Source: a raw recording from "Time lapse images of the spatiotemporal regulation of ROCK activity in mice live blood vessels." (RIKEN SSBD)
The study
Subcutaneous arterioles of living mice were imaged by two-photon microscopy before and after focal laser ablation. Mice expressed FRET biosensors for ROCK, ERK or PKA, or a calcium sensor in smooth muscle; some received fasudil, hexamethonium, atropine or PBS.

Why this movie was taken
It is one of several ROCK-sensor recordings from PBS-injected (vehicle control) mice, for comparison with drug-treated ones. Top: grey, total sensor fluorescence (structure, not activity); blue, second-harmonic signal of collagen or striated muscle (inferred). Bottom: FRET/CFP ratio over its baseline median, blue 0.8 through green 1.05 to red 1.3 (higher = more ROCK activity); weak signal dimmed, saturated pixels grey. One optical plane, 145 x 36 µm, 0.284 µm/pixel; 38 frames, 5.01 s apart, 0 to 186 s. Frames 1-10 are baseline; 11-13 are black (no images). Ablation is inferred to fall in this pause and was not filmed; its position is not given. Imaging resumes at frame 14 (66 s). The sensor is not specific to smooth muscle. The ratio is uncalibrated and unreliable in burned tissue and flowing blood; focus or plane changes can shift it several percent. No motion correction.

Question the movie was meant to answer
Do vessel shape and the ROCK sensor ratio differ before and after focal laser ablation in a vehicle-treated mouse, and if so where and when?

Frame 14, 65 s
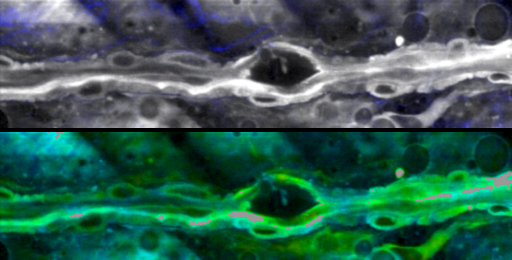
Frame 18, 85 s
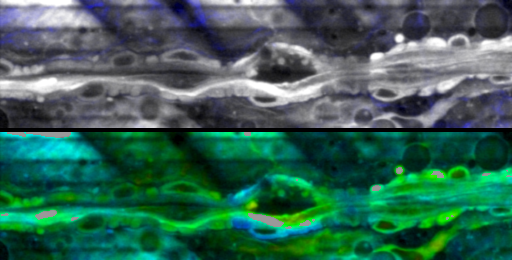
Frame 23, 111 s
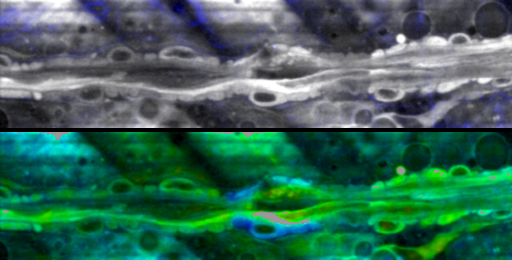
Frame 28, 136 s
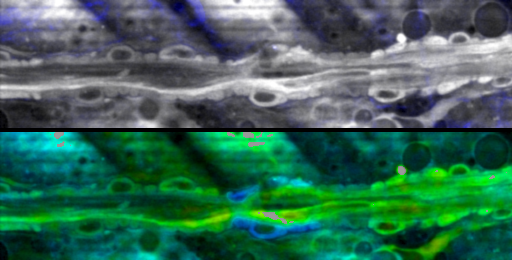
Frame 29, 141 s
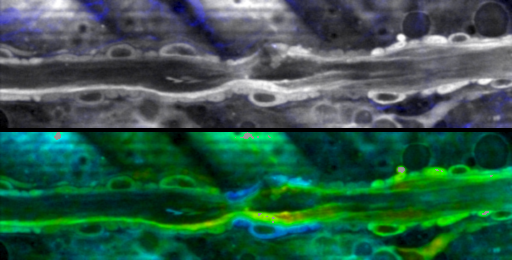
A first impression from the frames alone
The low ROCK ratio develops cell by cell after injury and appears on both walls at the same axial level. Seen: at 65 s these cells are near or only slightly below baseline. The outer cell opposite the rim is clearly low by about 75 s, the shoulder falls over roughly 75-96 s, and the roof stays near or above baseline until about 85 s and is low by 96-106 s. The low zones face each other across the lumen and have sharp edges. Established: arteriolar smooth muscle cells wrap circumferentially, so one long cell can be cut twice by a lengthwise plane, and neighbouring cells are coupled. Inference: the low cells may be a few injured muscle cells seen on both walls, or a failure passing from cell to cell. A delayed, staggered fall does not fit simple bleaching or burning at the laser pulse. Energy failure, calcium overload, sensor damage or acid quenching of the FRET acceptor are alternatives to true ROCK inactivation.

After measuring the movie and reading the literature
Injured arteriole's outer cells fade at different speeds
After a laser injury to a small artery, a few outer wall regions near the wound lost their ROCK-sensor ratio over 10 to 30 seconds at different speeds, on both walls in this movie; similar delayed falls on one wall were clear in two of five other movies, and the cause is untested.

What cannot be tested here comes first: there are no raw donor and acceptor channels, no control sensor, no viability dye and no stacks. The cause of the low ratio, the identity of the cells and the wrapping of one cell around the vessel all stay untested.

An arteriole hit by a focal laser pulse contracts, and most of its wall reports ROCK activity near or above baseline. A few outer regions do the opposite. In the main movie 5 of 5 tracked outer regions fell after imaging resumed, with time constants from 8 s (left floor block) to 29 s (roof). No connected low area exists in the first image after the pause; by 85 s one spans x=231-322, about 26 µm, and its ends then stay put. The inner floor layer does not fall. The nucleated cell is followed in place, so a plane change is unlikely to explain it, though two regions outside also drifted down slowly.

"Cell by cell" needs narrowing. All regions decline from the first frames; rates and starting levels differ, separate onsets are not shown. The wall opposite the visibly damaged rim falls fastest, which argues against a wave or a simple heat dose.

A clear delayed fall recurs in 2 of 5 other movies. In 200604 outer cells opposite the target fall from 0.94 to 0.86. In 200617 the shoulder beside the target falls from 0.99 to 0.88, while the opposite wall stays or rises, against the two-wall pattern. Low zones on both walls appear in 200604 and 191212, but their target walls are low from the start, so a delayed fall on both walls is seen once in six movies. 191212 is poorly measured, 200707 weak and 191229 lost its plane.

The best explanation is injury to a limited set of outer cells, probably smooth muscle. Energy failure with loss of phosphorylation is plausible: starved arteries lose phosphorylation of ROCK substrates (PMC5596101), but over an hour and with weaker contraction. Acid quenching of the acceptor remains a strong rival. An estimate of donor and acceptor, under assumed weights, shows the opposed change expected of true FRET loss in only 4 of 10 falling regions. Rupture is unlikely for the nucleated cell but possible in the left floor block, which dims.

The vessel stays narrowest at x=240, where both walls are low (30 of 51 px), but the match along the low zone is loose, and burned tissue could hold it.

The record does not mention the effect, the source paper was not found, and ten searches gave no equal. What is left as new is a local, seconds-scale fall, seen in few movies, with no proven mechanism.

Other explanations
1. Acid or ion quenching of a YFP-type acceptor, or sensor cleavage, in injured cells. For: YFP acceptors are pH-sensitive (PMC5607329); 6 of 10 regions lack opposed donor/acceptor change. Against: flat total in nuclear rim and shoulder, which thickness or focus change could mimic. About 35%.
2. Bleaching or burning at the pulse. Against for the main movie: no connected low area at frame 14, growth over 10-30 s, opposite wall fastest. For the 191212 target (0.85) and 200604 target (0.90, flat) it fits, as both are low from the first frame. About 5% for delayed falls.
3. Focus or plane change, or new cells entering the plane. For: plane changed across the pause, vessel moved, some regions changed total signal. Against: the nucleated cell is followed in place with flat total while the inner layer does not fall. About 12%.
4. Failure spreading from cell to cell. For: 200604, second segment listed about 15 s after the first; 200617, low area reaches from x about 300 to 363 in about 30 s. Against in the main movie: all regions fall together and the far wall falls before the shoulder next to the damaged rim. About 15%.
5. One circumferential cell cut twice. Left floor block and shoulder share x about 231-255, but tau 8 versus 20 s. Not testable in one plane.
6. Membrane rupture with sensor loss. Against: nuclear rim signal and dark nucleus persist to about frame 34. For the left floor block: signal falls to about 0.3-0.4 by the end, so rupture there is possible.

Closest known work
Nearest opened: PMC5596101 (passages): oxygen and glucose deprivation of arteries nearly abolishes phosphorylation of ROCK substrates MYPT1 and cofilin. Same: stressed arterial muscle losing ROCK output. Left as new: a live, seconds-scale, locally confined ratio fall after laser injury, at region-specific rates, with no such fall in the inner layer; its cause is untested.
PMC9722793 (opened, passages): necroptosis FRET sensor; ratio rises, then drops, possibly by sensor release. Other sensor, no vessel injury.
PMC11548655 (opened, passages): ROCK sensor rises with calcium in fibroblasts, so a simple calcium rise would not predict a fall. Cultured cells.
PMC5607329 (opened, passages): pH sensitivity of YFP acceptors; basis for rival 1.
PMC7383902 (opened, passages): review of intravital FRET imaging; passages found do not describe this.
PMC11406265 (abstract only): laser injury of brain capillaries constricts upstream vessels; no ROCK imaging in the abstract.

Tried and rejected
Wave from the burn: not supported in the main movie (far wall fastest, fixed edges), still open for 200604 and 200617. Instant burn: rejected for delayed falls only. General drift or bleaching: inner layer and left wall are flat or rise, but two outside regions declined slowly, so some background drift cannot be excluded.

191212: total halves as glare clears, so its 0.95 to 0.90 (tau 5 s) is weak; its second opposite region went 0.93 to 0.95. 200617 left shoulder: tau 33±21 s, poor. Fits with no decay (several controls and targets) were discarded.

Waist (distance between wall brightness peaks, frame 38 against frame 10): x=240, 30 of 51 px; x=280-320, 70-73%; x=220, outside the low floor, 78%; x=160-180, 95-98%. At x=260 it reads 59 against 55, inside the low zone, probably from the burned rim. The link between low ratio and narrowing is therefore loose.

Could display or processing create it? Smoothing blurs edges by a few pixels and mixes layers; saturated pixels in the inner floor are excluded; values were read from a colour scale ending at 0.8. None of these would make a fall confined to some cells over several frames. A single plane and about 20 unfilmed seconds around the laser pulse limit what can be said about shape and onset.

